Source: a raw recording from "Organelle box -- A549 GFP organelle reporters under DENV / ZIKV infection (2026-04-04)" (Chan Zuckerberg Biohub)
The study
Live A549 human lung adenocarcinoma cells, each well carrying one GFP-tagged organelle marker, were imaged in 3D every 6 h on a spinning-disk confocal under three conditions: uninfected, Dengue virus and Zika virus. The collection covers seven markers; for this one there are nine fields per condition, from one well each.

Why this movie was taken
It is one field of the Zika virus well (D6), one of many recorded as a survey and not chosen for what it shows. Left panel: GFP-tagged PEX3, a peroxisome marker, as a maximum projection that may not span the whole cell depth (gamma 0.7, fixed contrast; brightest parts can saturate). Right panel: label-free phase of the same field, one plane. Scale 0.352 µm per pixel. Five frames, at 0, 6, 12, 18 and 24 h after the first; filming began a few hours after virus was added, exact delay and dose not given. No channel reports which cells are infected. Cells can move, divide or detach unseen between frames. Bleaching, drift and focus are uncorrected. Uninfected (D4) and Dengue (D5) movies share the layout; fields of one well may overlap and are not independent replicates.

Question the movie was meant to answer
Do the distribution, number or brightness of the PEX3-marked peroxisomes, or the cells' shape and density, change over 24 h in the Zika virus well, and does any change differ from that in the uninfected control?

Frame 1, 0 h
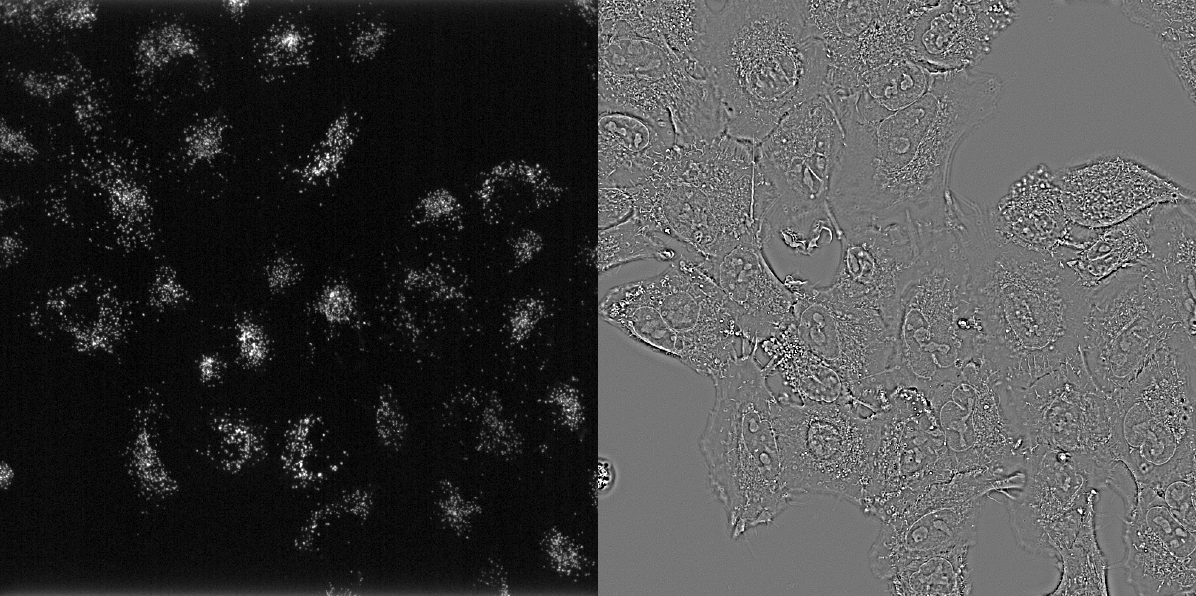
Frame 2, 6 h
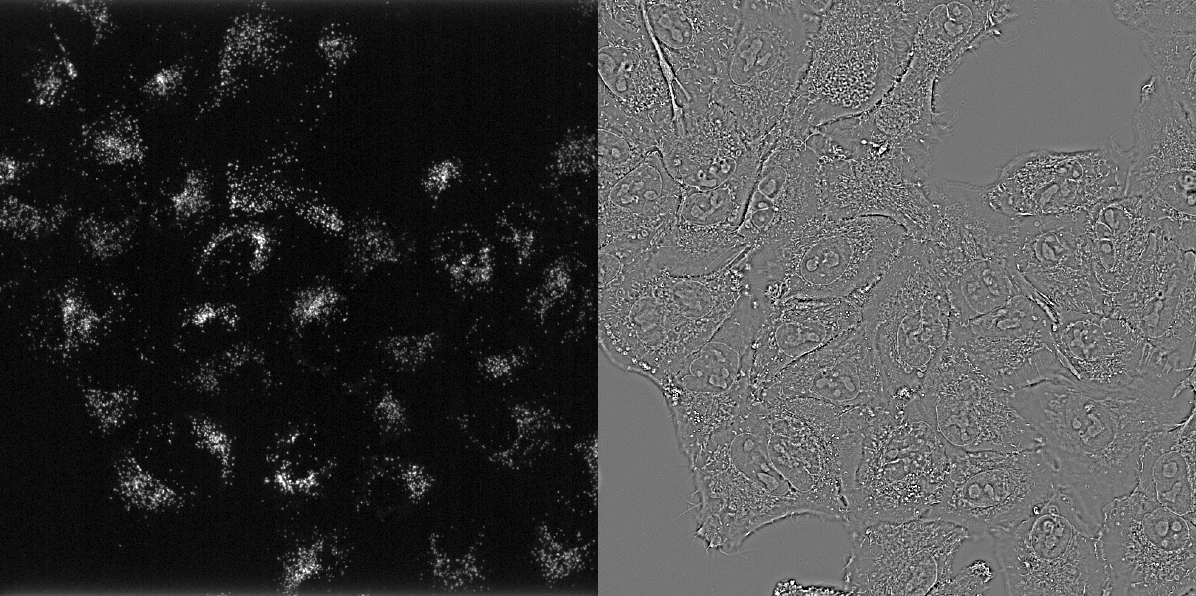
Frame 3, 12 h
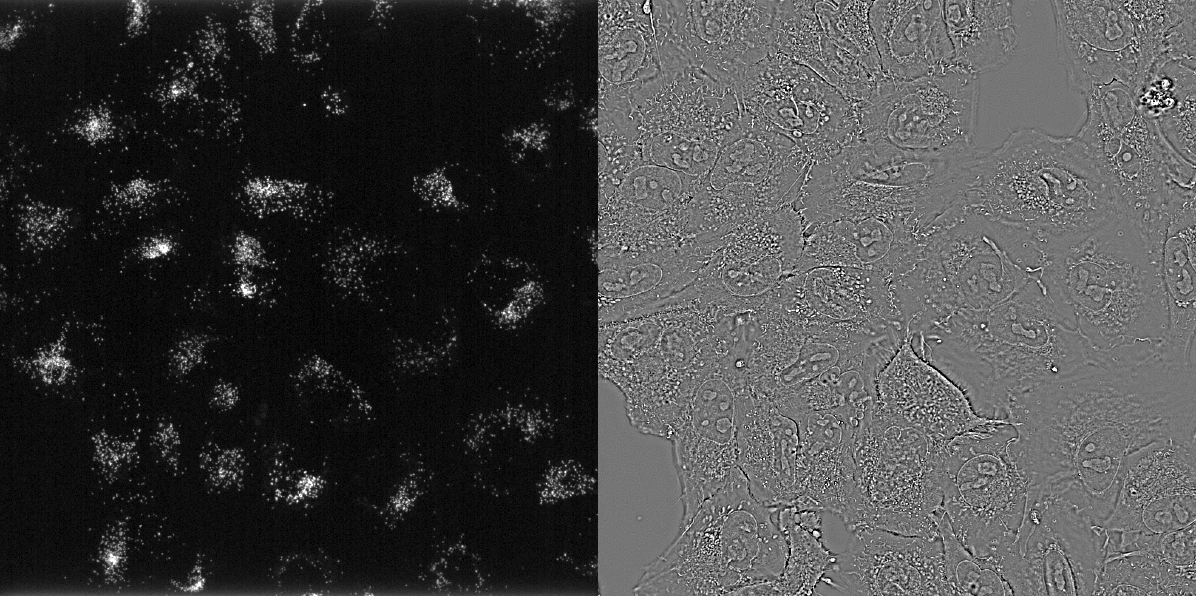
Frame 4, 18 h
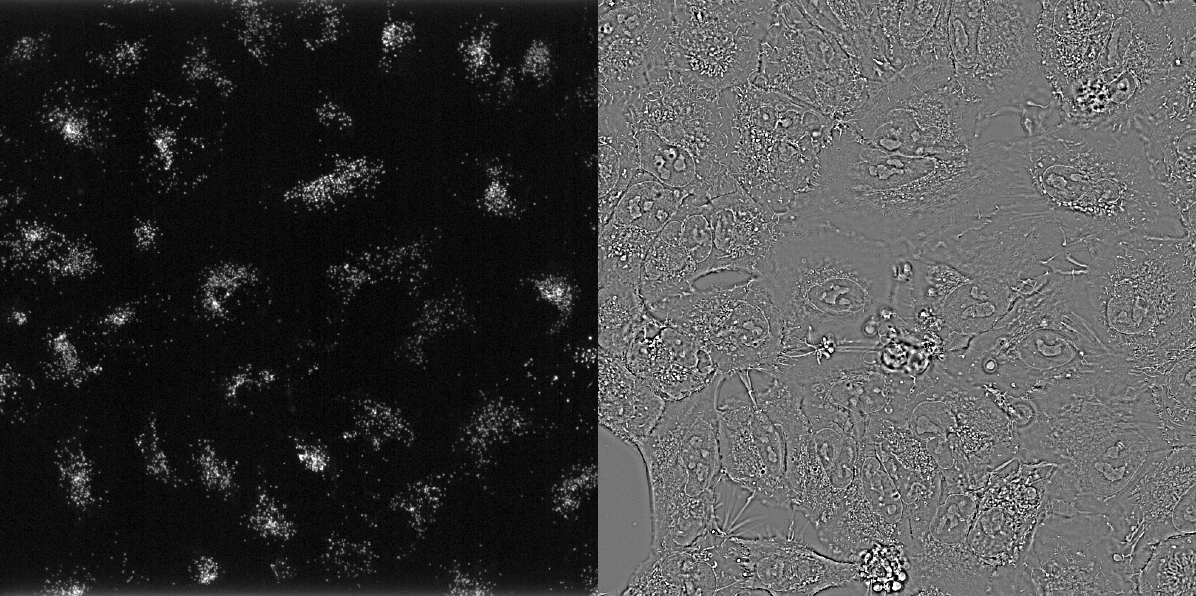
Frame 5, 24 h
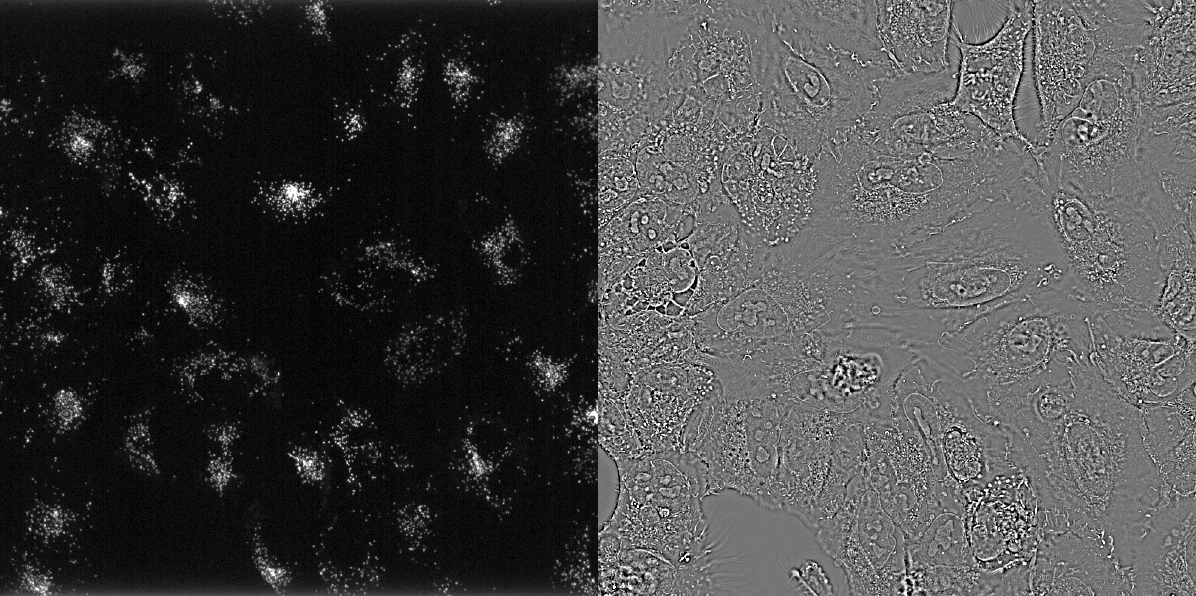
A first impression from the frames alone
A living-looking cell ends up among clear pockets crossed by thin strands while keeping its nucleus and peroxisomes. Seen: at 18 h a cell here is rounded with small clear pockets at its rim. At 24 h a honeycomb of clear pockets and strands surrounds or fills it, with nucleus and PEX3 puncta still present. My earlier comparison found similar cells in two other Zika fields and none in three uninfected fields. Established: Zika can cause ER-derived vacuolation in some cell types. Inference: vacuolation, shrinkage while tethered to neighbours by retraction fibres, or engulfment by a neighbour would all fit. Retained peroxisomes argue against simple lysis.

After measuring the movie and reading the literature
Shrunken cell ringed by clear, strand-crossed pockets
One cell late in the Zika movie keeps its nucleus and peroxisomes inside a ring of clear, strand-crossed pockets; similar cells were found at 24 h in all three virus-well fields opened and none of three uninfected fields, probably because the cell shrank while tethered to neighbours, but neither that nor a role for the virus could be proved.

The tests that would settle this finding, the 3D phase stack, a membrane or fluid tracer and viral antigen, are not available, and the one internal test I could run did not support my preferred reading.

Seen: at 24 h one cell at the left of the sheet is bordered by clear polygonal pockets separated by thin bright strands. Its nucleus has a clear border, and PEX3 puncta remain, 37 in the hand-outlined body and 21 in the ring. Viability cannot be read from these channels.

Not established: that one cell changed from 18 to 24 h. The pocketed 18 h cell lies about 25 µm away, drift is only about 15 px sideways, and a pocket-free 18 h cell fits better.

The likeliest reading, about 55%, is contraction away from neighbours with tethers left behind. Pockets sit at the rim, strands reach a neighbour-like outline and the nuclear edge faces a pocket. Uninfected cells show fibre-crossed gaps and fibre fans around rounding cells. A Dengue-well cell filled with small round vacuoles looks different, although it too has larger rim spaces. Against this, puncta are not depleted over pockets, 6 of 21 against 7.7 expected (p=0.31), and GFP there is above cell-free background. The projection may add puncta from overlapping cytoplasm, but intracellular vacuoles (about 30%) or engulfment remain open.

At 24 h similar cells were found in 3 of 3 virus-well fields (ZIKV_2, ZIKV_4, DENV_6) and 0 of 3 uninfected fields. In shuffled quadrants 6 of 12 virus-well and 0 of 12 uninfected were marked, two of the six sharing one cell, by a reader who had already seen the frames. By field p=0.10, from one well each. It is not Zika-specific in what was opened, and an infection effect is untested. A mild two-gap case occurs in an uninfected field at 6 h. The automatic score was also higher in infected fields but mostly found dying cells and shadows, with an uninfected rounding cell ranked third.

The record reports no phenotype and has no paper. The nearest opened paper reports rounding of Zika-infected A549 cells from about 24 h and detachment by about 60 h. Vacuolation is known in other infected cells. Only the ring's appearance is left as new, and it would be an expected intermediate of rounding (inference). Reported peroxisome loss is not contradicted by one cell of unknown status.

The deciding work is the archived 3D stack and a fluid tracer, with antigen staining and blind scoring in replicated wells. The structure is real; its origin and link to virus are open.

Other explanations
(1) Intracellular vacuolation, possibly ER-derived/paraptosis-like, about 30%. For: known in Zika-infected cells of other types; puncta over and between pockets; a truly vacuolated cell in DENV_6, where larger rim spaces coexist with foam, so a mixture is possible. Against: rim-only polygonal shape. (2) Engulfment/entosis, about 12%. For: the ring encloses the cell; a crescent wraps a compact cell in ZIKV_4. Against: no host nucleus seen pushed into a crescent around the main cell. (3) Mitotic rounding, under 3%: nucleus with border. (4) Focus or reconstruction artefact, under 3%: local. On cause, rivals to infection are crowding, spontaneous death and well-to-well differences.

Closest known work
Nearest opened: PMC9431523: Zika MR766 in A549, rounding lowers impedance from about 24 hpi, cells detached by about 60 hpi. Same cell line, virus species and broad timing; no strand-crossed pockets or peroxisomes in the passages read. Left as new: only the ring's appearance around a nucleus- and peroxisome-bearing cell, in a few cells. PMC6971992 (review, passages opened): ER-derived vacuoles and paraptosis-like death in Zika-infected cells, citing Monel 2017 (not itself opened); the rival explanation. PMC7508361 (passages opened): vacuolation in infected human myoblasts by electron microscopy at 48 h; other cell type. PMC8874546 (passages opened): peroxisome loss with Zika capsid in A549 at 72 h after transfection; retained puncta in one cell of unknown status do not contradict it. PMC6249643 (passages opened): label-free rounding and contraction in HeLa with other viruses. PMC7697661 (not opened, abstract): vacuoles in Zika-infected neural progenitors.

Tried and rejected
First pocket detector fired on border shadows and granules; its script failed at the drift step. Stricter version: 24 h counts ZIKV_2 32, ZIKV_4 32, DENV_6 37; uninfected 17, 2, 9. Viewed top hits were mostly dead/blebbing cells and edge shadows; the target ranked fifth and an uninfected rounding cell ranked third, so it is not used as a pocket frequency. Pocket grey level as lumen-versus-medium test: uninformative. Puncta in pockets against chance: no depletion, against simple gaps. Tracking 18 to 24 h: unresolved. Frame 1 of all six movies viewed: no comparable honeycomb noticed at that size. The first reader's 'two other Zika fields' was checked only for ZIKV_4.

